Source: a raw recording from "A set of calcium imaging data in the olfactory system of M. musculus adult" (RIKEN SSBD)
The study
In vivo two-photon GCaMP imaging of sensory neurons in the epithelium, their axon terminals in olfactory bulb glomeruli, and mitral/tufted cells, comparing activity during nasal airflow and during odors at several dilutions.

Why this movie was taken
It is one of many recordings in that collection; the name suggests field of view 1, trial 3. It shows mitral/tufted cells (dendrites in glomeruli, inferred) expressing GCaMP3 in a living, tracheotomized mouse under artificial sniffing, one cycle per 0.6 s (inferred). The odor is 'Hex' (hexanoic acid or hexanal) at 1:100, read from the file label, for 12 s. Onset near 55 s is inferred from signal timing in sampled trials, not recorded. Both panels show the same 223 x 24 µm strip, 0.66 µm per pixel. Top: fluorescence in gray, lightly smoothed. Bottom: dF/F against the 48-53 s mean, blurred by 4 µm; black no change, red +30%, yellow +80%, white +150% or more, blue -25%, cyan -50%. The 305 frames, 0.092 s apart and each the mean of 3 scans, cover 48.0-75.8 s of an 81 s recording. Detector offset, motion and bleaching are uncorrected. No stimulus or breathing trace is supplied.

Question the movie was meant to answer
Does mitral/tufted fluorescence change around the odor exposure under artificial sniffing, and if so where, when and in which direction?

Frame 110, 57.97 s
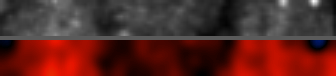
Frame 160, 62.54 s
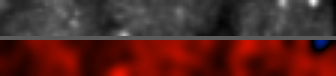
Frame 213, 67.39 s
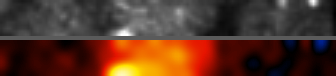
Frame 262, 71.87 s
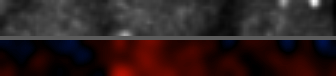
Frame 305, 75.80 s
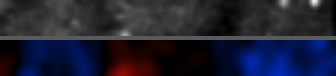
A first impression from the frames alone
The active area of the middle glomerulus widens at the step and stays wide during decay (spatial hysteresis). Seen: during the climb (63.82, 64.64, 66.20, 67.02 s) the response fills most of the territory but fades well before the dark gap. From 67.39 s the band next to the gap is also strongly raised, and during decay (69.40, 70.22 s) it is nearly as raised as the core. The 70.22 s core is about as strong as at 66-67 s, yet the edge band is much stronger, so amplitude alone does not explain the widening. Inferred: the step may recruit a different set of tufts or a subcompartment, for instance dendrites of other mitral/tufted cells or a zone released from periglomerular inhibition. This would make the step a different event from the climb and not simply more of it. A second, adjoining glomerulus that responds only late is an alternative.

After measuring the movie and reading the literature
Glomerulus edge widening vanishes after motion correction
The active patch in the middle glomerulus seems to spread to its right edge when its response surges, but once a one-micrometre slide of the tissue, one unusual bright spot and the response level are allowed for, no edge spread can be shown in any of four trials.

Does the middle glomerulus engage a new edge zone when its slow climb turns into a sharp surge? I could not show it in any of four trials. With motion corrected, core level strictly matched and one unusual bright spot left out, the edge differs between decay and climb by +0.049, +0.036, +0.017 and -0.011 of core, and all four intervals include zero. They are about ±0.1 wide, so a smaller loop remains possible.

The first reader's eye was not wrong. In uncorrected pixels the edge is 0.67 of core in the climb and 0.89 in early decay. But the tissue slides left by about 1.1 µm during the climb and slides back as the surge occurs. The right border is steep, so an unchanging activity map moved by the measured shift already gives 0.103 of the raw 0.186 loop here and 0.126 of 0.215 in trial 1. In trials 2 and 4 the tissue did not return, simulated motion gives about zero, and registration slightly increases the small loop. Motion is therefore about half the answer in two of four trials.

With looser matching a residue of 0.075-0.104 survived in all four trials, one interval including zero, and the edge half-decays 0.17-0.24 s later than the core in three of four. These count for the first reader. Yet the residue shrinks once a bright spot is removed from the core, and edge errors of half to one pixel carry it through zero. The step itself raises the edge ratio in one of four trials. Edge and core half-rise within 0.12 s of each other, and one component carries about 95% of variance.

What does repeat is finer. The spot (x172-188) loses share in decay while the adjacent stripe (x188-200) gains, in 4 of 4 trials, and this survives imposed errors of one pixel in either direction. I chose those windows after seeing these trials, and focus cannot be measured in one plane. Different dendrites are a possibility, untested.

Could processing do it? The 4 µm blur and uncorrected motion of the color panel help create the widening; I used the gray panel, itself smoothed, gamma-coded, 8-bit and averaged over three scans.

The step half-rises at 67.2-67.5 s in all four trials, about 12 s after the inferred onset, so it is probably an odor-offset response; stimulus times are not recorded. Such responses are published for mitral/tufted glomeruli (PMC13066794). The source paper could not be found.

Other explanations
1. The step recruits an edge subcompartment or a zone released from inhibition (about 0.05). For: loosely matched residue in 4 of 4; later edge half-decay in 3 of 4. Against: edge ratio rises at the step in only 1 of 4; strict test 0 of 4. Inhibition was not tested.
2. Neighbouring dendrites or tufts that decay differently, as cause of the spot-stripe difference (about 0.35-0.4). For: 4 of 4 trials, and it survives imposed errors of ±1 px in x or y (lowest value 0.18). Against: the two windows were chosen after seeing these same trials; cell identity unknown.
3. Change of focus or local deformation, as cause of the spot-stripe difference (about 0.4). For: axial motion cannot be measured in one plane, and the middle pattern match falls to 0.75-0.87 at the peak, though activity also lowers it. Against: right landmarks stay matched at 0.95-0.98 at the peak.
4. Lateral misregistration as cause of the edge residue. For: ±0.5-1 px moves the edge value through zero in all four trials. Against: three landmark sets agree.
5. Second adjoining late glomerulus (about 0.04). Against: the band climbs before the step along with the core.
6. Light from the right territory (about 0.03). Against: right territory loses share in decay in 4 of 4. The gap loses share in 3 of 4 but gains +0.22 in trial 1.
7. Bright spot brightness compression or indicator non-linearity: not separately tested; about 0.04% of gray pixels are near saturation.

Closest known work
Nearest: PMC13066794 (opened, passages). Two-photon imaging of mitral/tufted dendrites by glomerulus in mice shows odor-offset responses. Same: a glomerulus can be active after odor ends. Differs: one signal per glomerulus, no spatial loop.
PMC5890244 (opened, passages): sister mitral/tufted cells of one glomerulus differ in response timing. Same: a possible basis for patchy decay. Differs: spike recordings during sniffs, not imaging of offset decay.
PMC6265328 (opened, passages): microdomains in single glomeruli, about 5% of glomeruli in normal mice. Differs: odor tuning of sensory axons.
PMC3578271 (opened, passages): juxtaglomerular OFF cells. Differs: cell bodies.
PMC8059884 (opened, passages): slow rises and prolonged responses of glutamate signals. Differs: no within-glomerulus analysis.
PMC11908152 (search result only): varied mitral/tufted glomerular responses.
Left as possibly new: only the spot-versus-stripe difference in decay within one glomerulus.

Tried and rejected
The first registration failed on a library argument and was rewritten. Column-wise half-rise, peak and half-decay: no consistent travelling front. Uniform background added to a fixed map: at most 0.03 of loop. Three landmark sets: similar results. Left edge x108-125: widens in 2 of 4 trials (+0.14 in the main movie and trial 2), not in trials 4 and 1 (-0.05, +0.01). My earlier wording that motion explains most of the widening was too strong: it explains about half, in 2 of 4 trials. Bootstraps resample only 1-7 sniff-length blocks per phase (trial 2 has one block in the climb), so intervals are rough and trial 2's is too narrow. Not possible here: axial motion, a second odor or blank, raw unaveraged data.

